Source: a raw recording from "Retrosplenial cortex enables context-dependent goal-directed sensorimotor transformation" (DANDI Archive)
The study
Thirsty head-fixed mice lick for water after a brief one-whisker deflection, rewarded only under one of two background noises; licking after a tone is always rewarded. The authors image dorsal cortex and, in some sessions, aim a blue laser at one site per trial to excite inhibitory neurons.

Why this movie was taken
One of many recordings, not chosen for what it shows. Awake mouse PB187 (VGAT-ChR2, inferred), left cortex through the skull, jRGECO1a: brighter means more population calcium, but blood volume also alters brightness and no haemodynamic correction was applied. One dF/F panel, -2.5% (black) to +7.9% (white); anterior right, lateral up, midline at bottom; top right is outside the brain. Four 5 s trials are joined, so the picture jumps at 5, 10 and 15 s. Pink noise (whisker rewarded). Tone 1.0 s, whisker 6.0 and 11.0 s, tone 16.0 s; first licks ~1.4, 6.7, 11.4, 16.5 s, all with water. Laser 1 s from each stimulus: first at x 72%, y 31%, then a control site just off the left edge. A bright spot under the laser is an artefact. Frames average 5 raw frames (0.1 s), lightly smoothed; single cells unresolved.

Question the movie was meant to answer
How does cortical activity change, where and when, around stimuli, licking and laser in the rewarded context?

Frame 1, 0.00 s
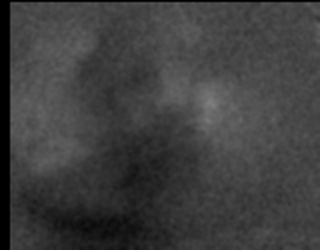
The left dorsal cortex is a sheet of connected sensory, association and motor areas, and here it is near rest, one second before a tone. As neurons fire, calcium enters them and jRGECO1a brightens, so each patch sums the activity of many cell bodies and their processes. In other work on rodents, a whisker deflection reaches barrel cortex through the thalamus within tens of milliseconds, then spreads to whisker motor cortex, while frontal and tongue-jaw motor areas help turn a cue into licking. Learned context can change how readily that happens. Blue light should drive ChR2-bearing inhibitory neurons, whose GABA silences nearby excitatory cells, testing whether a site is needed. The first laser site is anterolateral, probably in or near orofacial motor cortex.

Activity is uneven but modest. Most of the sheet lies close to baseline; a small anterolateral focus and a broad posterolateral band, probably including visual areas, are slightly raised, whereas posterior cortex beside the midline, probably retrosplenial, and a more central medial region lie below baseline. With no stimulus or laser yet, this probably reflects spontaneous activity linked to arousal or small movements, although uncorrected blood volume could contribute, especially near the midline vessels.

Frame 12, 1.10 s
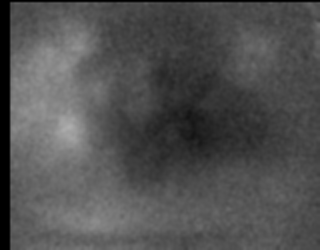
Before the tone, lateral central cortex, probably somatosensory, has spontaneous bouts of activity: calcium rises by 0.4 s, breaks into shifting patches, and is partly regained at 0.9 s. The probable visual areas brighten more steadily, while the dark retrosplenial strip recovers before the tone, so neither trend began with the stimulus.

As tone and laser begin, the pattern reorganises. Calcium in tongue-jaw cortex beside the lit site falls by about 1.4% in one 0.1 s step, larger than any in the preceding second, and stays low at 1.1 s; the somatosensory patches fade with it. This fits light-driven inhibitory neurons releasing GABA, whose silencing in other work spreads over about a millimetre, beyond the light itself (PMC6892606), but one trial cannot exclude another spontaneous trough. The faint glow just anterolateral of the target probably marks the light, because blue light brightens jRGECO1a without calcium (PMC4846379).

Posterolateral cortex, probably auditory, rises by about 1.3% by 1.1 s, as a tone response should. A compact focus also appears at the medial edge of the visual band and the retrosplenial strip is raised; arousal or the mouse seeing the laser could contribute. Licking has not begun, so it cannot explain these changes, though preparatory movement could.

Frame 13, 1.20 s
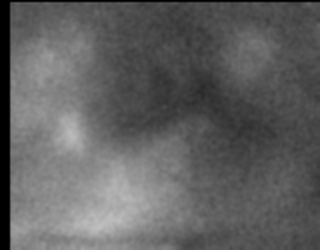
About 0.2 s after tone onset, posterior medial cortex joins the response. Calcium rises across the probable retrosplenial area and by about 3% in the central medial region, probably parietal and trunk or limb sensorimotor cortex, which was still low 0.1 s earlier. The central medial step is probably neuronal firing: in a calcium-insensitive tdTomato recording from the same series, a tone trial also brightens at once, but mainly beside the midline and only by about 1% this far lateral. The strip next to the midline may therefore mix firing with blood volume or brain movement. The rise precedes the first recorded lick by about 0.2 s, so tongue contact or water cannot cause it; tone-driven arousal, early body movement or the mouse seeing the laser could. The compact focus at the medial edge of the visual band persists.

Low activity now forms a narrower band from central somatosensory cortex to just medial of the laser target. That its medial part recovers while the laser stays on weakens the idea that inhibition alone caused the whole trough. The band near the target still fits local silencing, while the rounder glow beside it remains suspect as laser artefact.

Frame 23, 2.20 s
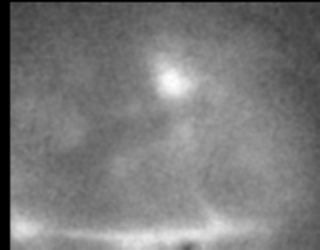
As licking begins, activity moves from posterior medial cortex into body and mouth maps. The retrosplenial response fades by 1.4 s, leaving the probable limb and trunk sensorimotor patches active. A compact lateral focus, probably orofacial somatosensory cortex, appears at 1.3 s, just before the recorded lick, so spout contact probably does not start it; jaw or tongue movement or preparation could. Touch and water probably drive its uneven growth to 1.9 s.

Tongue-jaw cortex beside the lit site stays near 1% from 1.3 to 1.8 s and exceeds 3% only after laser offset, when the focus surges to the brightest signal so far and anterior cortex brightens broadly. Release of excitatory cells from GABA could cause this, with the rebound firing that follows such silencing in other work (PMC6892606), but continued licking alone could also contribute. The glow beside the laser target lasts through stimulation and is nearly gone at 2.2 s, as an artefact should. The central trough largely fills before offset, so inhibition alone does not account for it.

From 1.7 s the midline strip and a branch brighten. Similar vessel-like lines brighten in the calcium-insensitive tdTomato recording, so blood volume or brain movement probably explains most of this signal.

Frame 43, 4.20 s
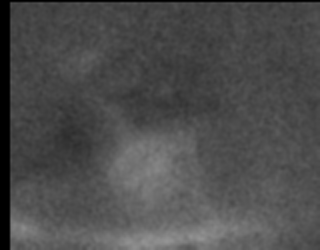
Activity passes from the mouth map to the body map as the reward period continues. The lateral focus, probably orofacial somatosensory cortex, peaks near 2.5 s and collapses by 2.9 s, so its drive has probably fallen sharply, perhaps with a pause or change in licking. Its growth half a second after laser offset makes brief rebound firing a poor sole explanation and favours sensory input or movement.

By 2.9 s, the probable limb and trunk sensorimotor cortex brightens up to a sharp lateral border, then concentrates posteriorly by 3.5 s and persists to 3.9 s. As it peaks at 3.5–3.6 s, probable barrel cortex doubles its signal for about 0.2 s, from 1.4% to about 3%. One movement, perhaps a postural shift with whisking, could engage both maps, though no body video confirms this.

Lateral somatosensory cortex then darkens; by 4.2 s most of the sheet is dim and the body patch weak. Falling arousal or movement could reduce firing, while delayed blood-volume increase could absorb light, so this need not mean active inhibition. The midline signal dips by 3.4 s, flares for about 0.1 s at 3.6 s, then fades, so brain movement probably adds to any slow vascular change.

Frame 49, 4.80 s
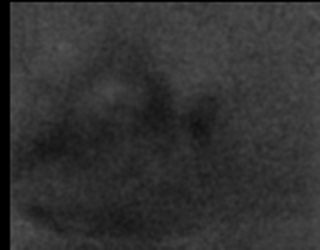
The body map falls quiet, and dorsal cortex slides from reward-period activity into a broad trough. Calcium in the probable limb and trunk sensorimotor patch drops sharply by 4.4 s, about as fast as the indicator can clear after firing falls. A weaker arc just posterolateral to it, probably barrel or neighbouring somatosensory cortex, rises at 4.3–4.4 s and fades by 4.6 s. This could be a last shift of activity between body maps, perhaps with whisker movement, though no video confirms that.

From 4.6 s, signal sinks below baseline in central somatosensory and probable retrosplenial cortex, while lateral and anterior cortex stay closer to it. Lower arousal or less movement probably contributes, with blood volume possibly deepening the slower decline. The laser ended at 2 s, so central troughs can form without light, but this gradual slide differs from the abrupt tongue-jaw drop at laser onset.

The midline signal dims quickly alongside the body patch, so brain movement or medial cortical firing may explain more of it than slow vascular change.

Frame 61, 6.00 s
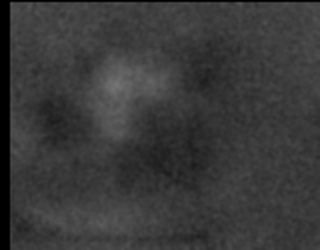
The 5.0 s cut starts a different trial, so the new pattern is not a continuation of the body-map decline. In the second before the whisker deflection, spontaneous activity is uneven. Probable visual cortex is raised through 5.9 s, while a trough links central medial cortex to an anterolateral focus by 5.2 s, then shallows. No laser is due before 6.0 s, so troughs there can also arise without light. A curved patch occupies lateral somatosensory cortex by 5.6 s and shrinks to a compact focus by 5.9 s.

At 6.0 s whisker cortex probably answers the deflection. Calcium rises by about 1.6% in one frame at the expected place of barrel cortex and by 1.1% at secondary whisker cortex, posterior to the earlier focus. In other work on a similar task, whisker deflection excites just these two areas first (PMC8285666). Self-initiated whisking remains possible in a single trial.

Probable visual cortex drops by about 1.2% in the same frame, as the control laser begins, so light reaching the posterior edge may already be recruiting inhibitory neurons there. The probable retrosplenial strip rises slightly. No licking has been recorded in this trial yet.

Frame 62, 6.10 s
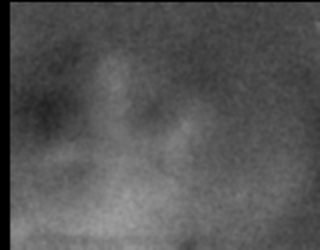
Within about 0.1 s of the whisker deflection, medial cortex joins in broadly while whisker cortex peaks. Calcium in the probable primary and secondary whisker areas climbs another 0.6–0.7% and narrows to an elongated patch, as a brief touch response should, though self-generated whisking could add. The largest rise, about 3%, is in the probable retrosplenial area and central medial cortex, filling the earlier trough. A separate elongated patch, probably limb sensorimotor cortex, appears farther lateral and anterior, and medial frontal cortex, probably including whisker motor cortex, gains about 1.8%. Away from the midline the speed favours neuronal firing; beside it, blood volume or brain movement may contribute. The first lick is still about 0.6 s away, so tongue contact and water are excluded.

The first trial's tone also recruited posterior medial cortex, suggesting a shared drive such as arousal, early movement or seeing the laser.

Posterior cortex, probably visual, stays dark near the control site. In sibling VGAT-ChR2 recordings the same light darkens posterior cortex even without a stimulus or lick, and in a tdTomato recording it does not. The control light therefore probably silences cortex at the posterior edge of the map.

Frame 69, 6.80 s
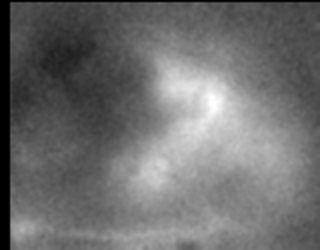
Between the whisker cue and the first lick, activity runs through the body map and then into face and frontal cortex. The probable limb and trunk sensorimotor patch brightens by 6.2 s as the retrosplenial response fades, probably reflecting early posture or limb movement. A compact lateral focus, probably orofacial somatosensory cortex, appears at 6.3 s, about 0.4 s before the recorded lick. Spout contact therefore cannot start it; jaw, whisker or paw movement, or preparation, could.

From 6.6 s a bridge joins the two patches, and by 6.8 s its anterior bend, probably tongue-jaw cortex, surges to about 7.6%, with a frontal arc, about 0.1 s after licking starts. In the first trial the surge waited for laser offset, 0.7 s after the first lick; here the laser is still on but at the control site. That favours real silencing earlier, though the cue differed and these are single trials.

Posterolateral cortex, probably lateral visual and neighbouring auditory areas, stays dark while frontal areas surge, as expected if the control light holds it under inhibition. The midline line returns, probably vascular or brain movement.

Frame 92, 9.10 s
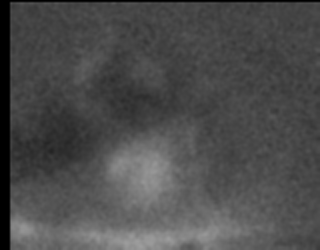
Sensorimotor cortex repeats the first trial's order: activity leaves the mouth map and then fills the body map. The frontal arc and anterior bend fade by 7.2 s, so they mark a brief phase around lick onset. The lateral focus, probably orofacial somatosensory cortex, outlasts them, tightens by 7.6 s and has largely collapsed by 8.0 s, when the probable limb and trunk patch brightens within a sharp anterior border. That patch weakens from 8.3 s, leaving a posterior remnant at 9.1 s. Because cue and laser site differed, this order probably follows licking, reward or posture.

Posterolateral cortex, dark throughout the control light, recovers by about 1.5% within 0.2 s of its end at 7.0 s, as release from light-driven inhibition should look. No comparable anterior surge follows, consistent with the first trial's surge including release from inhibition at its own site, though lick timing differed.

The midline brightens strongly by 7.2 s, before the body patch, beside a thin vessel-like branch. This weakens my 4.80 s link between the two and again favours blood volume or brain movement.

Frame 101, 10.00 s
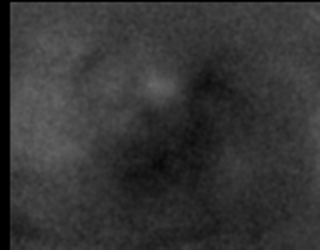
The body map winds down through a last shift, not a simple fade. The probable limb and trunk sensorimotor activity moves anterolaterally by 9.4 s, sending a narrow extension forward, then declines from 9.6 s and is faint at 9.8 s. My "posterior remnant" was therefore premature: different body-map neurons were still being recruited, perhaps by changing posture or paw movement. Probable visual cortex, dark at 9.2 s, rises by 9.4 s, while a weak lateral somatosensory focus appears at 9.8 s, recalling the first trial's late arc. The midline signal fades by 9.4–9.6 s, before the body patch, again separating the two.

The 10.0 s cut starts another trial, so its deep trough is not the end of this decline. One second before a whisker cue, central medial cortex and a branch toward anterolateral cortex are low, beside raised probable visual cortex and a small somatosensory focus. This resembles the 1.1 s pattern without any laser, so ongoing brain state can probably produce it.

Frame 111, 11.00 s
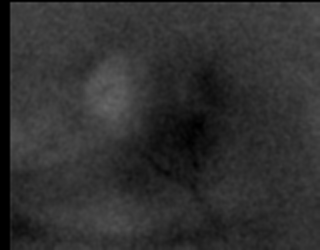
Barrel cortex probably responds to the whisker deflection at the end of this otherwise spontaneous second. Lateral somatosensory activity first shifts among patches, with a compact focus by 10.7–10.8 s that is gone by 10.9 s. At 11.0 s a rounded patch stands farther posterior: calcium there rises by about 1.3% in one frame, with a smaller rise at secondary whisker cortex. The same places rose by a similar amount in the 6.0 s cue frame, so a touch response is more likely than chance whisking, although two trials are few.

Probable visual cortex drops by about 1% in the same frame, again as the control laser begins, which fits light-driven inhibition at the posterior edge.

Probable retrosplenial cortex darkens abruptly at 10.7 s as visual cortex brightens, then recovers by 10.8 s, so its modest rise at 11.0 s began before the cue. The speed suggests neuronal firing or brain movement.

The central medial trough persists without laser. Fine, branching dark lines within it look like vessels, so blood volume or movement probably adds to reduced firing there.

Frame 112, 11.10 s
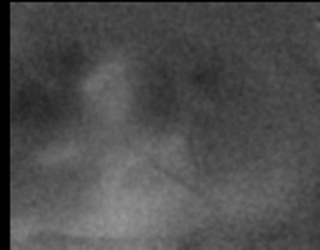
Medial cortex joins abruptly about 0.1 s after the whisker deflection, repeating the 6.10 s pattern. Calcium rises most in the probable retrosplenial area and spreads into central medial cortex, ending at a fairly sharp anterior edge, with a rise of about 2% in medial frontal cortex, probably including whisker motor cortex. The first lick is about 0.3 s away, so tongue contact and water are excluded. A third such response, across tone and whisker cues, points to a shared drive such as arousal, early movement or seeing the laser, rather than touch alone.

The probable barrel patch peaks at about 1.7% and extends toward secondary whisker cortex. Because it followed both whisker cues but not the first tone, touch probably evoked part of it.

Posterior cortex, probably visual, is dark, with a small raised focus at its medial edge. Inhibition driven by control light fits this darkening, while the medial rise needs another cause.

The medial trough fills within 0.1 s, by more than blood volume or movement is likely to add there, so it was probably mostly low firing; the dark vessel lines stay in place, arguing against a large brain shift.

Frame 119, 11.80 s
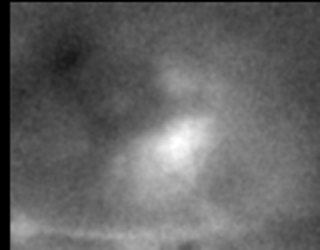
Activity again runs from posterior medial cortex into the body map, then the face map, but this time the body map surges most. By 11.2 s the retrosplenial response starts to fade and the probable limb and trunk sensorimotor patch is bright and sharply bounded; the probable barrel patch has faded, as a brief touch response should. The lateral focus, probably orofacial, is clear by 11.3 s, just before the 11.4 s lick, so spout contact again cannot start it.

By 11.6 s this focus has extended anteriorly and the body patch's anterolateral end brightens, while its posterior part weakens. That end, probably forelimb cortex, surges by 11.8 s as the lateral focus fades, perhaps with paw movement during licking. Mouth then body is therefore not a fixed order, as 9.10 s suggested.

Posterolateral cortex, probably lateral visual and neighbouring auditory areas, sinks to almost 2% below baseline while the control laser is on, probably through light-driven inhibition. The frontal and body surges therefore proceed without it, and need no laser offset. The midline line returns at 11.8 s as dark vessels blur within the patch, so brain movement may exaggerate the peak.

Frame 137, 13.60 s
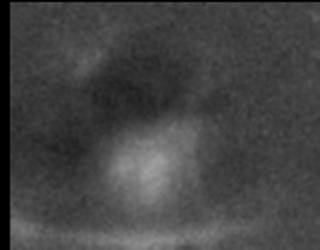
Face-map activity gives way to the body map, restoring the mouth-then-body sequence after the early body surge. The probable forelimb peak subsides by 12.1 s as the lateral orofacial focus recovers and tightens; that focus is gone by 12.7 s. The limb and trunk patch then re-forms farther posteriorly, bright and sharply bounded by 13.0 s, and weakens by 13.6 s. My 11.80 s rejection of this order was therefore too broad: the early surge was an extra phase, and all three trials show the later handover 1.3–1.6 s after the first lick. This probably follows a change from licking to posture or limb movement, though no video confirms it.

Posterolateral cortex rises by about 1.3% in the 0.1 s after the control laser's end at 12.0 s, repeating the 7.0 s release, which supports real inhibition there. No broad surge follows elsewhere.

Lateral somatosensory cortex sinks from 13.0 s, probably from reduced orofacial drive, with delayed blood absorption possibly deepening it. A posterolateral streak, perhaps auditory or secondary whisker cortex, persists weakly. The midline is near its ceiling by 12.7 s, before the body patch peaks, again favouring vascular change or brain movement over shared firing.

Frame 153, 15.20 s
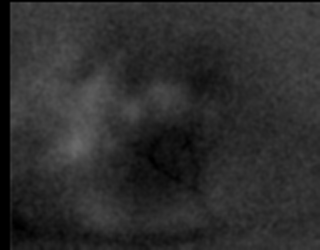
The body map is recruited once more, then shuts down as activity moves into lateral somatosensory cortex. The probable limb and trunk patch broadens anterolaterally by 13.9 s, so its weakening at 13.6 s was not yet the final decline. It drops sharply by 14.1 s, probably as limb or postural drive ends. The midline falls with it, too fast for blood volume alone; brain movement or shared medial firing must explain more than I allowed at 13.60 s. By 14.7 s a lateral somatosensory patch and a brief anterolateral focus appear; only the lateral patch strengthens at 14.9 s. Similar late lateral activity closed both earlier trials, perhaps reflecting renewed whisking or face movement.

The 15.0 s cut starts the last trial. At 15.2 s, 0.8 s before the tone, raised visual cortex beside a deep central medial trough repeats the pre-cue pattern without laser, so the mouse probably returns to a similar waiting state. Dark vessel lines and midline suggest blood volume or brain position contributes.

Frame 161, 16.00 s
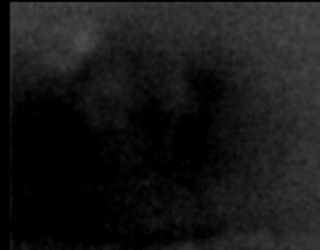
Posterior cortex falls from its raised pre-cue state into the deepest trough of the recording, mostly before any stimulus. The probable visual areas dim sharply between 15.3 and 15.5 s, about as fast as jRGECO1a can clear, so synchronous firing there has probably stopped. The probable retrosplenial strip darkens with them, and patchy lateral somatosensory activity weakens. My "waiting state" at 15.20 s is therefore transient, not a steady condition.

After a partial recovery at 15.9 s, posterior cortex plunges to the display floor at 16.0 s, as the tone and control laser begin. Visual cortex also dropped as the control light came on at both whisker cues, so light-driven inhibition at the posterior edge probably adds to the spontaneous fall; the floor hides its true depth.

A posterolateral patch, perhaps near auditory cortex, tightens at 16.0 s but existed by 15.5 s, so the tone did not start it. Probable barrel cortex loses about 0.8% in this frame, whereas it gained 1.3–1.6% at the two whisker cues, which supports a touch response there.

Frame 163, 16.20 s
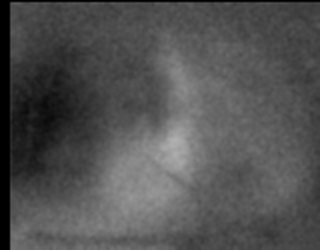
Tone-triggered activity pulls most of the cortex out of its trough within 0.2 s. By 16.1 s calcium has risen by nearly 3% in the anterior part of the probable retrosplenial area and by more than 2% in central medial and tongue-jaw cortex, with a faint peak at a lateral, probably orofacial, focus. By 16.2 s the central medial response is broad, the probable limb patch is brightest, and a strip joins it to lateral cortex. Licking is 0.3 s away, so movement preparation, early movement or arousal could drive this, as could rebound from the trough.

Cortex nearest the control site lags. Posterior retrosplenial cortex gains only about 1% at 16.1 s and catches up at 16.2 s, and the probable visual areas stay darkest. Inhibition driven by the control light probably holds them down, so their delay need not be the natural order of the tone response. A sharp, stationary vessel argues against a large brain shift.

At the same delay after the first tone, tongue-jaw cortex near the anterolateral laser was low; here it has risen well above baseline. That partly restores local silencing as an explanation, although starting states differed.

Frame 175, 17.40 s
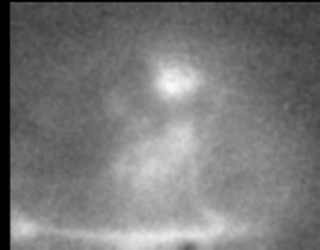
Face-map activity gradually overtakes the body map as licking proceeds. By 16.4 s the probable limb and trunk patch is bright and sharply bounded, and a compact lateral focus, probably orofacial, is clear 0.1 s before the recorded lick, so spout contact again cannot start it. At 16.6 s, just after the lick, a curved bridge joins the two patches and frontal cortex brightens weakly. The bridge then fades as the focus tightens and climbs to its peak here at 17.4 s, probably driven by continued tongue, jaw and water input.

In the first trial the bridge-like anterior activity came only after laser offset; its early appearance here supports real silencing there. The focus, however, strengthens late in both tone trials, so rebound at 2.20 s is a weaker explanation for it.

Posterolateral and probable visual cortex stay low until the control laser ends at 17.0 s. The posterolateral part then gains about 1.3% in 0.1 s, a third release locked to the light rather than to licking. The midline brightens by 17.0 s while the body patch weakens, and the dark vessel blurs, favouring vascular change or brain movement.

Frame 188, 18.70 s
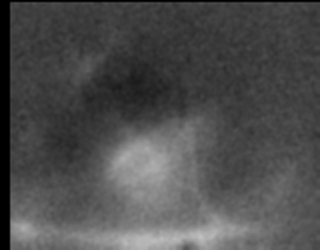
Mouth-map activity hands over to the body map again, now in all four trials, about 1.3–1.6 s after the first lick. The lateral focus, probably orofacial, drops sharply by 17.6 s as the probable forelimb end of the body patch brightens, then returns briefly at 17.7 s, an overlap recalling the 11.80 s surge, perhaps paw movement during licking. By 18.0 s the focus is gone and limb and trunk activity is concentrated farther posteriorly; it widens forward again by 18.3 s, then weakens by 18.7 s. Because this order survives different cues and laser sites, a change from licking to posture or limb movement probably drives it.

Lateral somatosensory cortex sinks gradually from 18.0 s, deepest just posterior to the lost focus. Reduced face input, with delayed blood absorption, fits this slow, spreading decline better than a single abrupt stop. A faint posterolateral streak, perhaps auditory or secondary whisker cortex, persists, as at 13.6 s.

The midline dims at 18.3 s while the body patch is bright, then flares at 18.5 s, too fast for blood volume alone; brain movement or medial firing must contribute.

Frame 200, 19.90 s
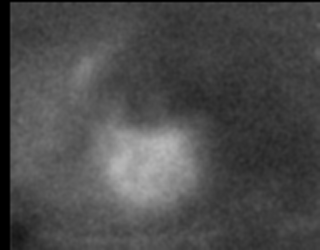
The body map, far from winding down, reaches its strongest activity of this trial. The probable limb and trunk patch climbs from 18.9 s and peaks at 19.4–19.6 s, so its weakening at 18.7 s was only a lull. A brief lateral focus, perhaps orofacial, at 19.1 s and a small anterolateral spot at 19.3 s precede the peak, then fade, perhaps reflecting face and paw movement before a larger limb or postural movement.

The posterolateral streak, perhaps auditory or secondary whisker cortex, strengthens at 19.4–19.7 s, and probable visual cortex brightens broadly by 19.6–19.7 s as the body patch spreads laterally. A movement with whisking, self-made sound or arousal could recruit all three. By 19.9 s they dim, but the body patch remains active 3.4 s after the first lick, when earlier trials had quieted, so shutdown probably follows behaviour rather than a fixed delay after reward.

The midline and its branch fade from 18.9 s while the body patch climbs, arguing against shared firing and favouring vascular change or brain movement.

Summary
Dorsal cortex worked as linked sensory and motor maps that were recruited in a loose sequence whenever a cue led to licking and water. Before cues, probable visual cortex was often raised and central medial cortex low (0.0, 10.0, 15.2 s), although the last trial fell into a deep posterior trough by 16.0 s. Probable whisker cortex rose at both whisker cues (6.0, 11.0 s) and probable auditory cortex at the first tone (1.1 s). Within 0.1–0.2 s of every cue, calcium rose in probable retrosplenial and central medial cortex (1.2, 6.1, 11.1, 16.1 s). Around licking, a lateral focus, probably orofacial cortex, and the probable limb and trunk patch became active, with surges at 2.2, 6.8 and 11.8 s. About 1.3–1.6 s after the first lick the mouth map fell and the body map took over (2.9, 8.0, 12.7–13.0, 18.0 s). Activity then waned, except in the last trial. Posterolateral cortex was dark during each second of control light and recovered when it ended (7.1, 12.1, 17.1 s). Firing best explains fast changes away from the midline; a calcium-insensitive tdTomato recording shows that the midline signal can arise without calcium.

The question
Partly answered. In the rewarded context, a whisker cue is followed by a 1.3–1.6% rise in probable barrel cortex within one frame, not seen at either tone. Medial cortex joins within 0.1–0.2 s, then mouth and body maps around licking (6.3–6.8, 11.3–11.8, 16.4–17.4 s), then the body map. With the anterolateral laser, tongue-jaw cortex fell by 1.4% at onset, stayed near 1% to 1.8 s and exceeded 3% only after offset; with control light it rose during stimulation (6.8, 11.8, 16.6 s). This supports local silencing, but from one target trial. The control light is not neutral: it probably silences posterior cortex, as in sibling VGAT-ChR2 recordings and unlike the tdTomato one. Without unrewarded-context or no-lick trials in this movie, context, reward and movement cannot be separated.

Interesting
1. The mouth-to-body handover recurred in all four trials despite different cues and laser sites. It could mark a change from licking to postural or limb movement after reward. I am confident of the order, but unsure of its cause and of the map identities. Body video, lick-by-lick timing and mapping by limb and tongue touch would test it.

2. The lateral focus appeared before the recorded lick at 1.3, 6.3, 11.3 and 16.4 s, so spout contact probably does not start it. Jaw opening or motor preparation could. Confidence is moderate, because lick times are approximate. Jaw video or muscle recording, and cued trials without licking, would help.

3. Control light aimed off the map darkened posterolateral cortex by 1–2% in all three control trials, with release within 0.2 s of offset. It could be spread of inhibition from ChR2-bearing neurons at the edge. Confidence is fairly high that it is tied to the light, lower for the mechanism. Electrical recording there, and trials with the laser blocked or in mice without ChR2, would test it.

